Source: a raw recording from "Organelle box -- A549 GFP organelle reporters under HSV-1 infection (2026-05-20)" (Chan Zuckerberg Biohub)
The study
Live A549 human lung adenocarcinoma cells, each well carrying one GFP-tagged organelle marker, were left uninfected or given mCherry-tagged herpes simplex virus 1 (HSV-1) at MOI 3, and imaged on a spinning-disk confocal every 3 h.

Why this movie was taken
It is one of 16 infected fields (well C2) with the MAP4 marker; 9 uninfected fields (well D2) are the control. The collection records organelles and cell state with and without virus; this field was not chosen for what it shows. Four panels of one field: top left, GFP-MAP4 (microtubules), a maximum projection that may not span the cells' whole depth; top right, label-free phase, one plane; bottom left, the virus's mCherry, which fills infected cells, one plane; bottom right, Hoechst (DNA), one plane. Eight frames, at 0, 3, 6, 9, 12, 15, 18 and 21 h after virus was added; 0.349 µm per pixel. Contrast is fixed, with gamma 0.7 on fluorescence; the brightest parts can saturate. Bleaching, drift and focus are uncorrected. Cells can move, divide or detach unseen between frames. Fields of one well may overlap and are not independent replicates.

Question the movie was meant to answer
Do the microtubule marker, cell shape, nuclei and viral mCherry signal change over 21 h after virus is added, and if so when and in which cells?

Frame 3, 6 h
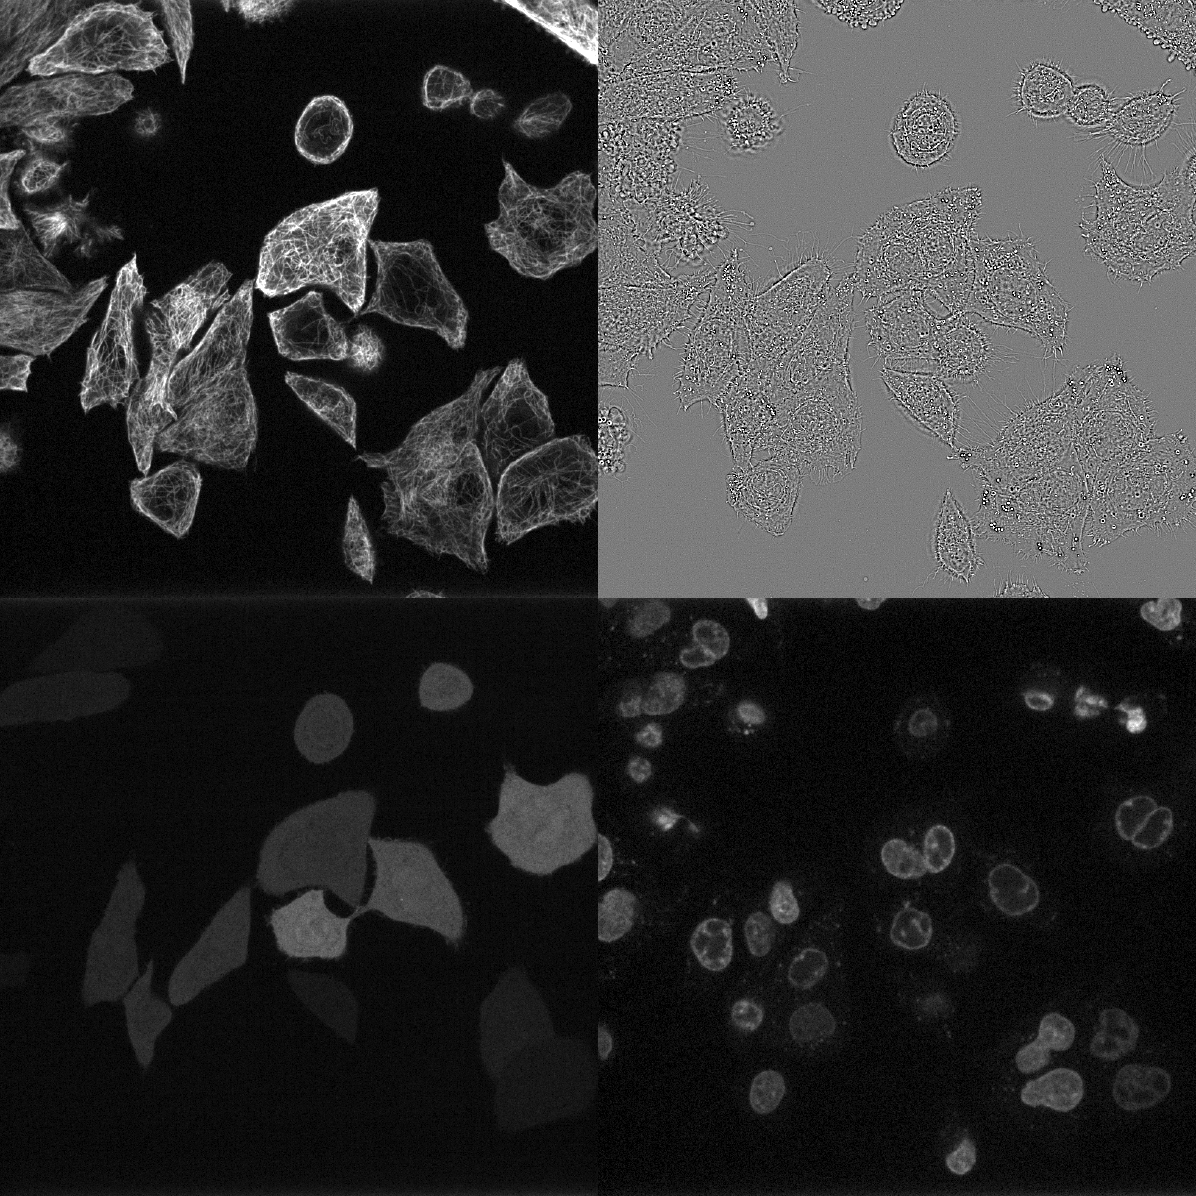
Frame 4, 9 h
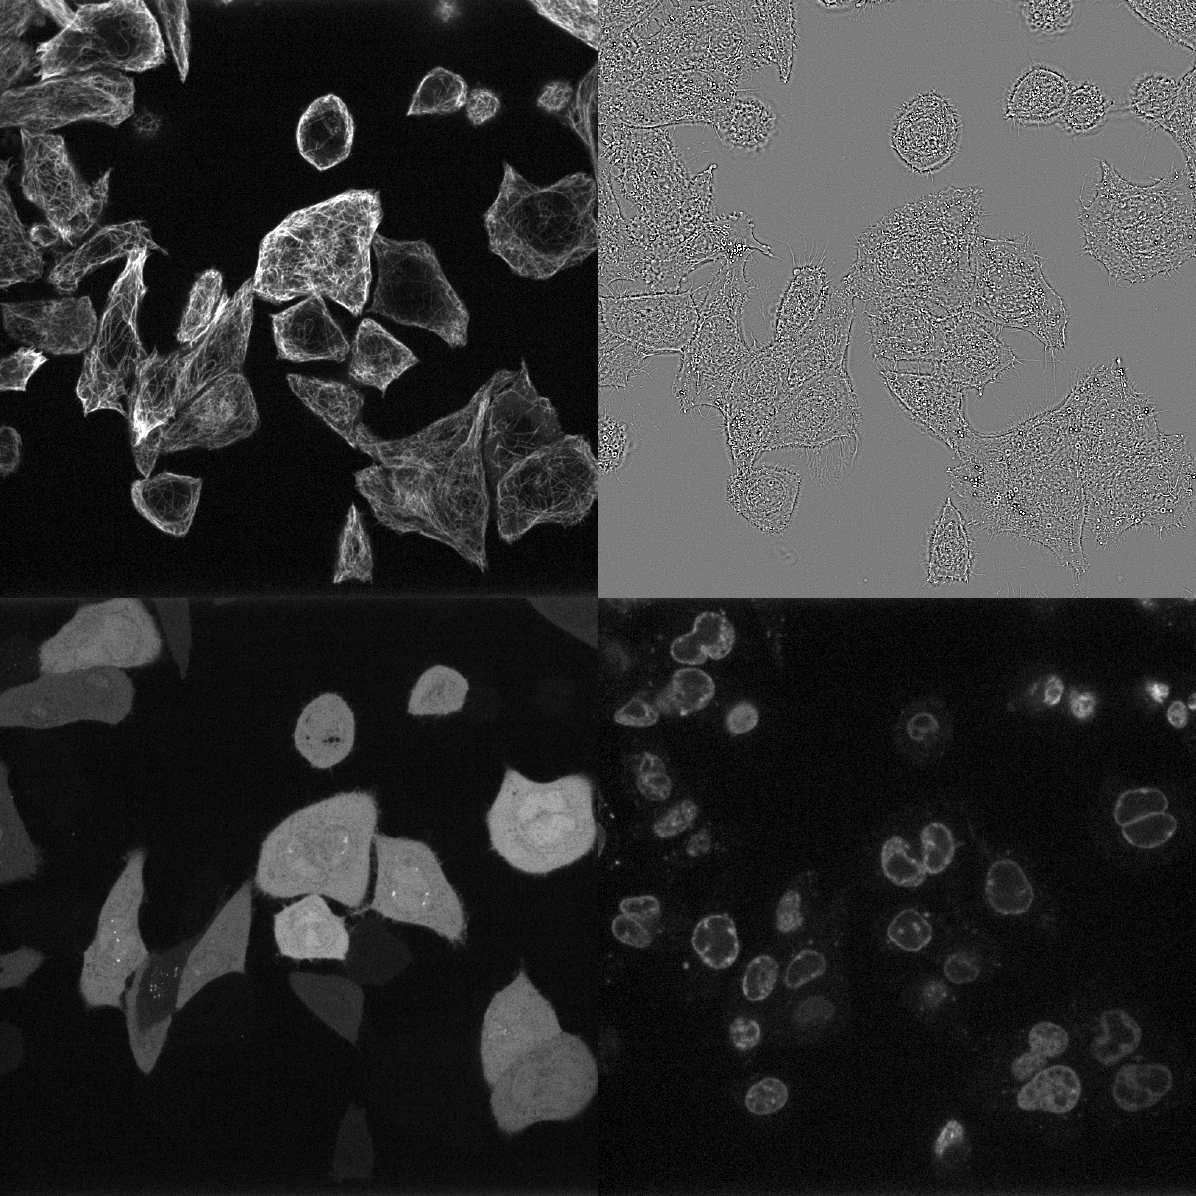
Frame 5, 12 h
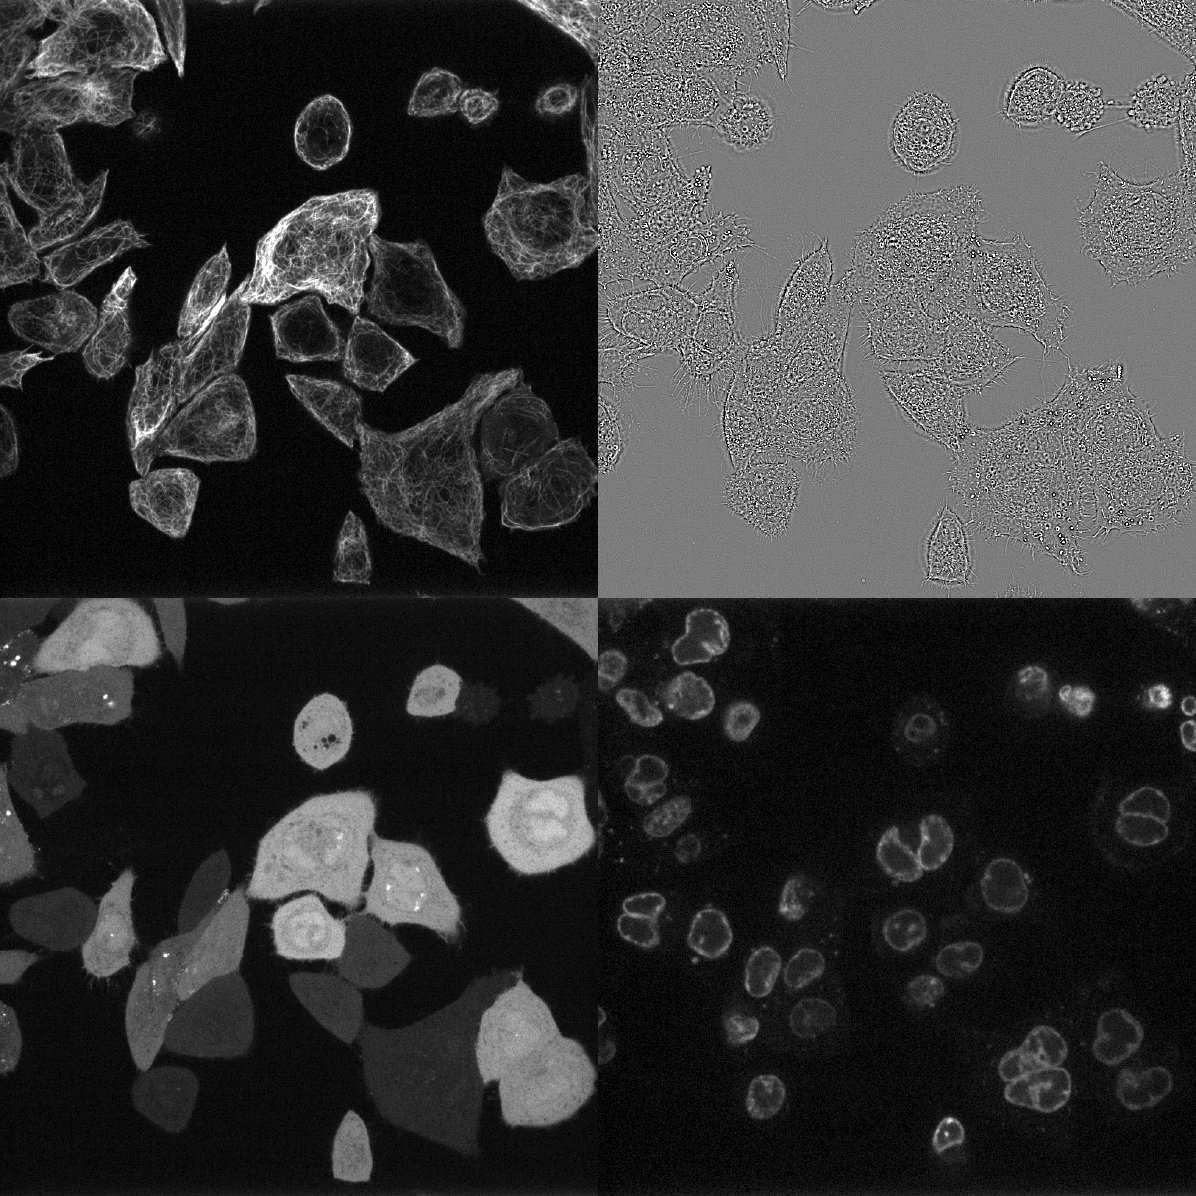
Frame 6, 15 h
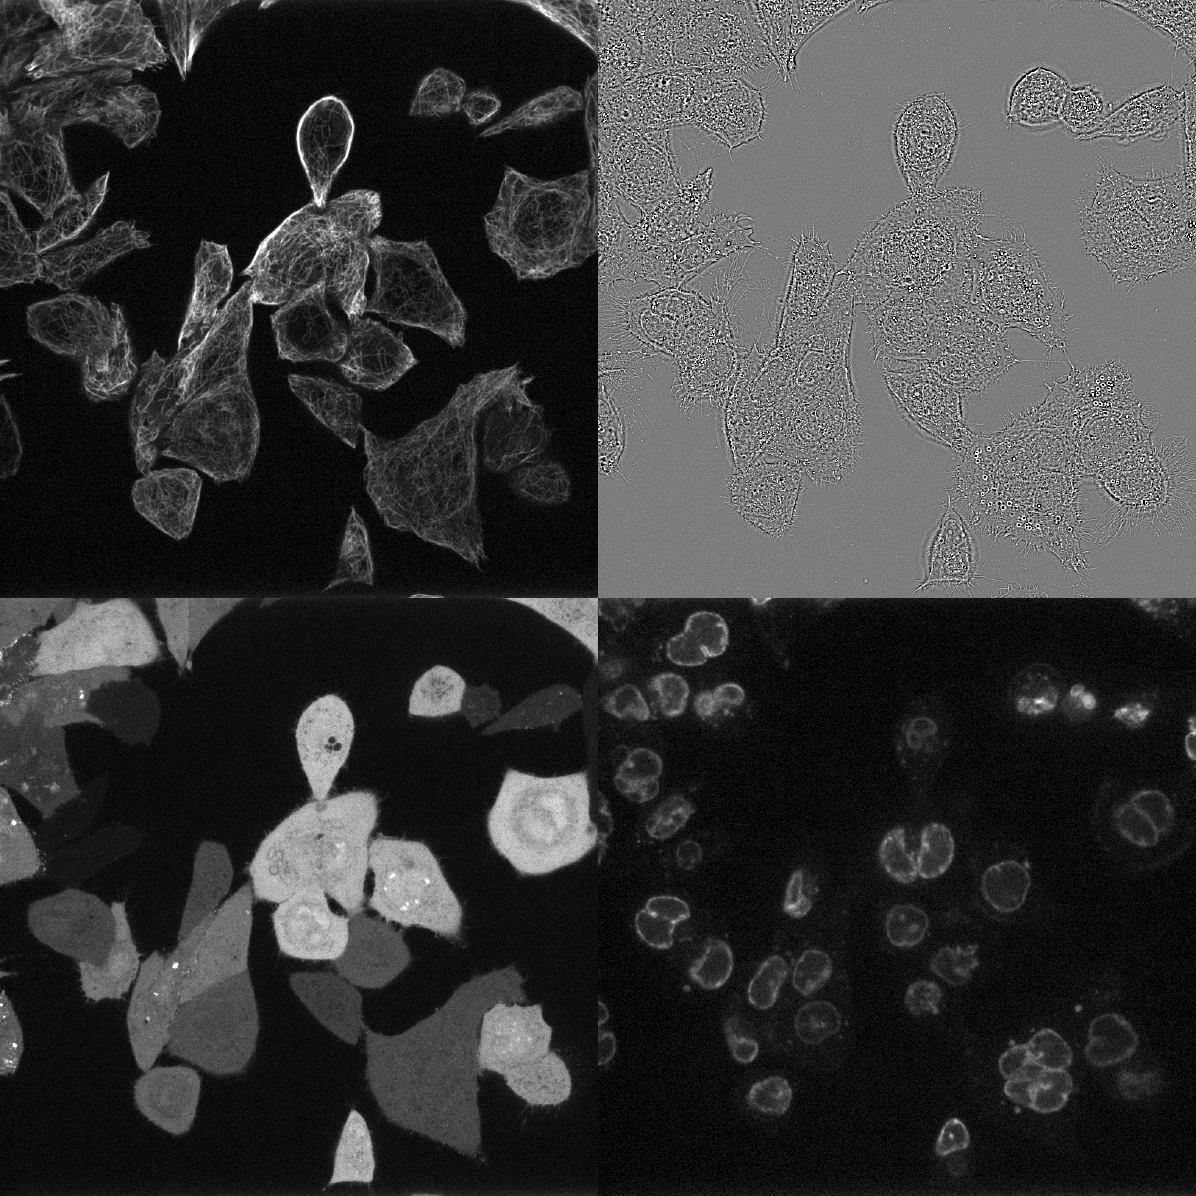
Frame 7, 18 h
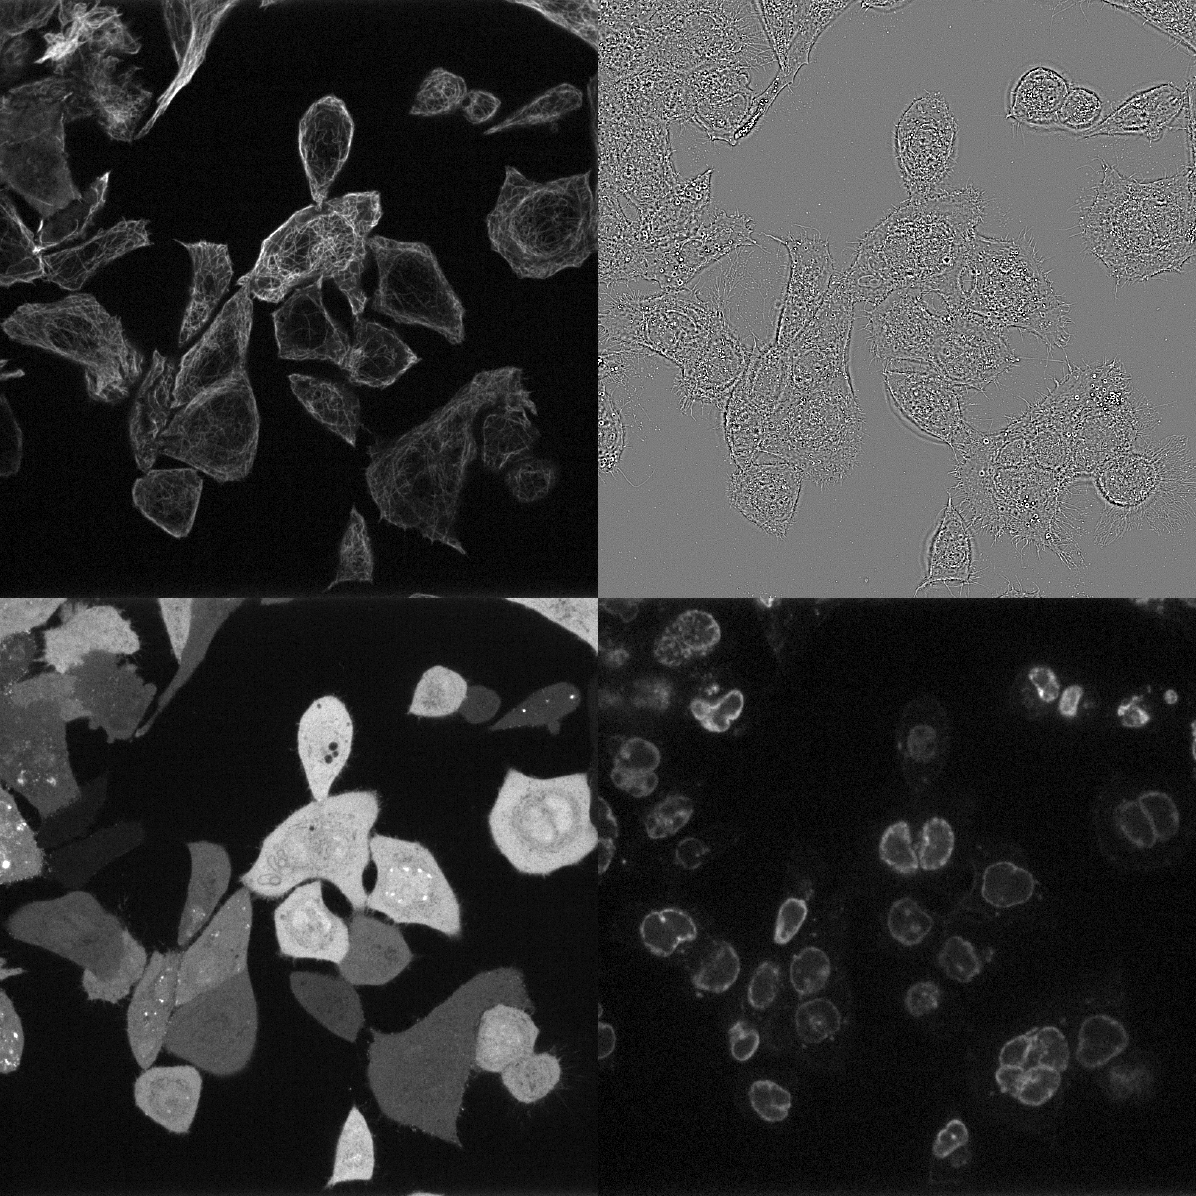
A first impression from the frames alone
An early-expressing cell loses its converging microtubules, then rebuilds a ring-shaped array around its nuclei while staying spread. Seen: the MAP4 array thins at 6 h and leaves only fine filaments at 9 h. From 12 h curved filaments encircle the nuclear pair and persist to 21 h. mCherry becomes zoned over the same period, with bright nuclei, a dimmer collar around them and a brighter outer cytoplasm. Known: HSV-1 can disrupt centrosomal organisation and use non-centrosomal nucleation sites. Inference: the cell passes through a dispersal phase and then a second, nucleus-centred organisation, and the dim collar may be membrane organelles gathered inside the ring and excluding the soluble reporter. If general, late infection would mean re-patterning of microtubules rather than simple loss.

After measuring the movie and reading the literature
Microtubules circle the nuclei in herpes-infected cells
In one herpes-infected lung cell the microtubules over the two nuclei thin out, and those beside the nuclei run around them in a ring that is there by 6 to 9 hours and lasts to 21 hours; many other nuclei in the same well show a similar ring late on.

What the data cannot support comes first. The ring is not rebuilt from 12 h, it does not track mCherry level among nuclei at the same hour, and the dim mCherry collar is not general (8 of 49 nucleus-frames). No test of centrosome, growth site or depth can be run on these projections.

The right-hand binucleate cell starts with MAP4 filaments converging over its nuclei. That peak, relative to the cell mean, goes 1.99, 1.42, 1.23, 0.96 from 0 to 9 h, and over-nuclear MAP4 relative to outer cytoplasm falls from 1.17 to 0.26, recovering to 0.40-0.65. What remains beside the nuclei runs around them: the tangential index rises 0.09, 0.42, 0.64, 0.74 and stays 0.79-0.87 to 21 h, above all 60 control placements from 6 h. A rise in the cell's mean MAP4 from 118 to 162 at 9-12 h is a partial recovery in 1 cell, and focus could produce it.

Similar order appears elsewhere. Index above 0.6 was found in 5 of 64 nucleus-frames at 0 h and 30 of 60 at 9-21 h over four infected fields of one well; ring with a MAP4-poor nucleus in 1 of 64 and 16 of 60. Three of three other infected fields show the rise. Two uninfected fields stay low (median 0.15, 343 nucleus-frames). They are blurred, but blurring infected images kept their high scores, so quality alone is unlikely to explain the gap; crowding may. Frames repeat cells and fields share a well, so these are not independent counts.

The likeliest account is ordinary: the central array is lost during infection and remaining filaments skirt swollen nuclei. Retraction is the strongest rival: cells narrow around their nuclei, and at 6 h order rises as that distance shrinks (rho -0.60, n 22). Support for swelling is mixed, with a correlation at 15-21 h (0.46) but none at 9 h.

Loss of the radial array at 6 and 16 h is published in fixed U2OS cells (PMC9262197), dispersed nucleation late in infection is reviewed, and nucleus-circling bundles were seen with an ICP0 mutant (PMC2882321). What remains new in the papers read is only the live timing and the measured ring persisting to 21 h. The maximum projection could create or exaggerate the dark centre, and could account for the 9 h dip; it does not readily create sharp circling filaments. The archive's GFP z-stack of this cell, with EB1 and pericentrin imaging, would decide.

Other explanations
1. Cell retraction and geometry, whatever the cause: about 20% as the main cause, and a likely contributor. For: 0 h nuclei already score a median 0.37; distance from nucleus to the cell-mask edge falls from a median 3.0 to 1.6-2.1 µm by 6-12 h; at 6 h order rises as that distance falls (rho -0.60, n 22); no link to mCherry. Against: target area is steady from 6 h, and order rises within the 1.5-4 µm class, 0.37 to 0.62.

2. A distinct second, nucleus-centred phase, as the reader proposed: about 12%. For: MAP4 in 1 cell rises 118 to 162 at 9-12 h. Against: ring already 0.64-0.74 at 6-9 h, and no filament is seen to arise from the nucleus.

3. Projection or focus: about 8% for the whole finding, about 30% for the 9 h dip alone. The projection may miss filaments over a thicker nucleus and could by itself make the dark centre. It cannot readily make the tangential filaments, which are sharp.

4. MAP4 reporter loss or bleaching: explains field-wide dimming (299 to 121), not the pattern.

Collar as organelles inside the ring: untested. In the target it lies within the ring, but thickness, nuclear envelope or optical section would also dim it. Across nuclei with mCherry above 80 the collar/outer ratio was below 0.95 in only 2 of 10 at 9 h, 2 of 11 at 12 h and 4 of 28 at 15-21 h, and unrelated to ring order, so it is not general; neighbouring cells of different brightness contaminate that ratio.

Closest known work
Nearest, opened: PMC9262197: U2OS, HSV-1 MOI 3, fixed at 6 and 16 h; radial array and MTOC less pronounced by 6 h, lost in most cells by 16 h, network more compact, more juxtanuclear vesicles. The Fig 8 caption suggests it shows the same loss of convergence. What is left as new: live single-cell timing and a measured ring at the nuclear edge.

PMC2882321 (opened at matching passages): Vero; an ICP0 RING mutant gives microtubule bundles that circumscribe the nucleus, wild type disperses tubulin into globules. Same: nucleus-circling microtubules in HSV-1 infection. Differs: mutant there; here filaments persist to 21 h.

PMC7503644 (opened at passages) and PMC5850386 (opened at passages): reviews; the centrosome is no longer the main MTOC and microtubules arise from dispersed sites including the TGN, with US3/CLASP and VP22 stabilisation. No nuclear ring in the passages read. Pasdeloup 2013, which they cite, was not opened.

PMC8546703 (not opened, seen): cites HCMV Golgi-derived MTOC and nuclear rotation, a different virus.

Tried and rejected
Within-time mCherry test: no relation at any time, counts against a direct infection dose effect. mCherry collar as a general feature: rejected, 8 of 49 nucleus-frames below 0.95. Control power: blur of 1.5, 2.5 and 4 px with dimming to 0.3 and noise left the late median at 0.59, 0.56, 0.55 and 0 h at 0.35-0.38, so the measure survives image quality loss; this does not mimic crowding or overlapping cells. Saturation: none in the target crop. Field-wide dimming: real, but does not make the pattern. Random-centre null: index near 0, while real nuclei score 0.3-0.4 at 0 h, so filaments skirt nuclei even before expression. First nuclear mask broke up and was replaced by a convex hull. Faint non-nuclear Hoechst arc from 12 h: too weak to interpret. Uninfected binucleate cells: not tested. A check sites were hand-picked and illustrate only. Two last searches were refused.

